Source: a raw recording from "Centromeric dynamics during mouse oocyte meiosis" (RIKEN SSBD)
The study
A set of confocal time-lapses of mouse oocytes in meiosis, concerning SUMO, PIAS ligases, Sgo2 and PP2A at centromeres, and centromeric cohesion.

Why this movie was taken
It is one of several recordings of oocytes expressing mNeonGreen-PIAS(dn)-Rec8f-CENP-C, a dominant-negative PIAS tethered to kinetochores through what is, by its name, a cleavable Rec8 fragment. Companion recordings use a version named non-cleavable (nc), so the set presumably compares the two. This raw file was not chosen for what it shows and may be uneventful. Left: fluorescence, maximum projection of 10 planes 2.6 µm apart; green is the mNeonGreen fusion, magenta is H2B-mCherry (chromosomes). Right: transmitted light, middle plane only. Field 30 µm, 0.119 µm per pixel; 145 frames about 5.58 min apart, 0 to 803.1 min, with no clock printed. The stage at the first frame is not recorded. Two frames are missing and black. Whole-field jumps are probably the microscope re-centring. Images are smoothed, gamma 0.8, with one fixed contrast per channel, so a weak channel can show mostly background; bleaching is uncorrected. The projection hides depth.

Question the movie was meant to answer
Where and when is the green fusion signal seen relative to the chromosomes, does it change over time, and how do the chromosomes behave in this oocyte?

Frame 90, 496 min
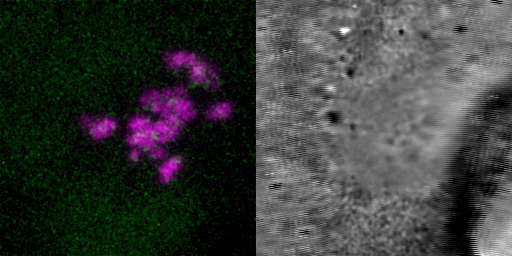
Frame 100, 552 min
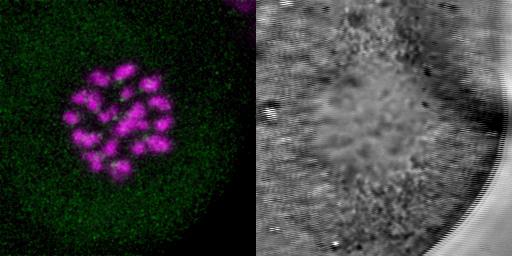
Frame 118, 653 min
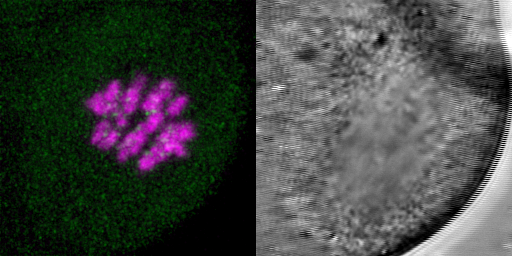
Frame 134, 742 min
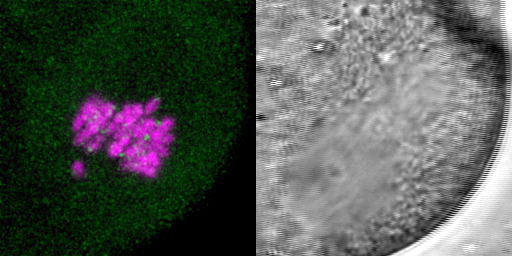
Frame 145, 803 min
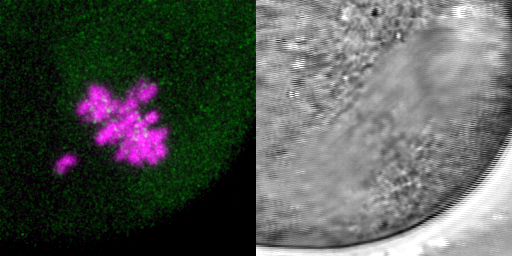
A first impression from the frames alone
Small chromatin bodies move in and out of the metaphase II plate, with one size-matched pair on opposite sides. Frames: a small H2B-mCherry body stands apart at 686, 708-714, 742, 753 and 775 min and cannot be picked out separately at times in between. At 781-786 min, two bodies of similar size lie about 8 and 9 µm out on opposite sides. One is isolated at 803 min. The main group never divides. Knowledge: single chromatids cannot biorient stably, so they wander between pole and plate, and centromeric cohesin is all that holds dyads together in meiosis II. Inference: one dyad may have lost centromeric cohesion early, which is the defect a tethered PIAS(dn) might be expected to cause if SUMO ligation supports Sgo2-PP2A protection. Mono-oriented dyads are a real alternative, identity across frames is not proven, and non-cleavable companions also show strays.

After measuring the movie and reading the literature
Stray chromosomes beside a metaphase II plate
In one mouse egg, one or more small chromatin bodies stood apart from an otherwise undivided metaphase II plate in 13 of the last 22 frames, but the images cannot tell whether they are whole misaligned chromosomes or single separated sister chromatids.

The test that would settle this finding failed and the next best is equivocal. Green kinetochore foci on the strays do not rise above noise (1 of 14 readings), so sisters cannot be counted. Integrated H2B does not decide either. Of 14 stray readings, 8 lie nearer a whole dyad than half of one without brightness correction, but only 5 after a 1.25-1.35-fold correction. The 6 late readings are 0.80-1.09 of a median dyad; the 8 early ones are 0.42-0.56, as chromatids would be. There was no oocyte without the fusion.

What is seen is this. After the first division, about 20-22 objects segment at prometaphase II, and they gather into a plate that never divides. In 13 of frames 124-145 a body stands apart, mostly at the lower left, 5.8 to 8.5 µm from the plate centre along the spindle axis. In 8 of 40 late frames it is at least 2 µm clear of the plate. At frame 141 bodies stand on both sides, 7.9 and 9.1 µm out. This is the only frame with two fully isolated opposite bodies. A third protrudes above at that time and two form a train at frame 144, so 'one matched pair' does not hold.

Could the raw-data handling have produced it? Not the presence of the bodies: they are bright, unsaturated, on no duplicated frames, and move near the plate. But the maximum projection of planes 2.6 µm apart can make one body look two-fold dimmer from frame to frame, hides strays above or below the plate, and lets bodies seem to join it. Apparent returns and size matches are therefore weak evidence.

Other oocytes: a body at least 2 µm clear occurs in 0/54 frames of cleavable L44 and in 5/47, 1/58 and 30/30 frames of three non-cleavable oocytes. The 5/47 case is a small wanderer at 0.42 of its dyad median, seen on both sides. Strays are thus not specific to this version, and the strongest case is one where the tether should persist. That is one oocyte, not a rate.

I slightly prefer transient misalignment of intact dyads (about 50%), with split sisters (about 30%) or a mixture (about 15%) remaining open. Mono-orientation, cohesion loss and any role of PIAS(dn) are untested. The nearest paper opened, PMC11442388, already describes oscillating chromatids and misaligned chromosomes in mouse metaphase II. The probable source, Ding et al. 2018, was not available to read; a later paper cites it for SUMO and PIAS maintaining cohesin after anaphase I.

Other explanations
1) At least one dyad split into single chromatids (about 30%). For: opposite positions at f141; early readings of half a dyad; single chromatids in mouse metaphase II can oscillate between poles. Against: late readings 0.80-1.09; a third body; only one frame with two isolated opposite bodies; no identity or kinetochore count.
2) A mixture, one chromatid earlier and dyads later (about 15%). For: early and late readings differ about two-fold. Against: the same apparent body swings two-fold within one or two frames (f134-136, f139-141), so coarse planes alone could do it.
3) Late imaging stress loosening the plate (about 5%). For: strays are confined to the last 22 frames. Against: the plate stays compact; not testable without a control.
4) Duplicate frames, debris or polar-body chromatin: unlikely (no duplicates; bodies lie along the spindle axis near the plate and merge with it).
Cause: nothing here ties strays to PIAS(dn). By its name this version should leave kinetochores at anaphase I, and the strongest scatter is in one non-cleavable oocyte (30/30 frames).

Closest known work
Nearest paper opened: PMC11442388. Same: time-lapse of mouse metaphase II in which single chromatids oscillate between poles or stay in the plate, and whole chromosomes or chromatids misalign. Differs: Sycp3 knockout or kinase inhibitors, with labelled centromeres that identify each body. Left as new here: only that strays of unknown type occur in this one cleavable PIAS(dn) oocyte.
PMC12618256 (opened): REC8 degradation makes up to four single chromatids scatter in live mouse eggs. Differs: cohesion loss is induced and chromatids are counted.
PMC12436617 (opened): single chromatids when separase is not inhibited after anaphase I; cites Ding 2018.
PMC8629431 (passages opened): centromeric REC8 cleavage and later loss of protection; mechanism only.
Ding et al. 2018: not in PMC by search, not opened; presumed source.

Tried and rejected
My first draft called the strays dyad-sized from the 6 late readings alone; using all 14 and correcting for brightness withdrew that. Green foci on strays: at noise. Comparing constructs with a simple distance threshold: it also catches protruding plate dyads, so a 2 µm gap was used. Tracking a body through the plate: objects merge. Counting chromosomes at the end: the plate overlaps (12-15 segments when compact). In non-cleavable L12, 22-26 segments at f99-145 suggest but do not prove separated sisters.

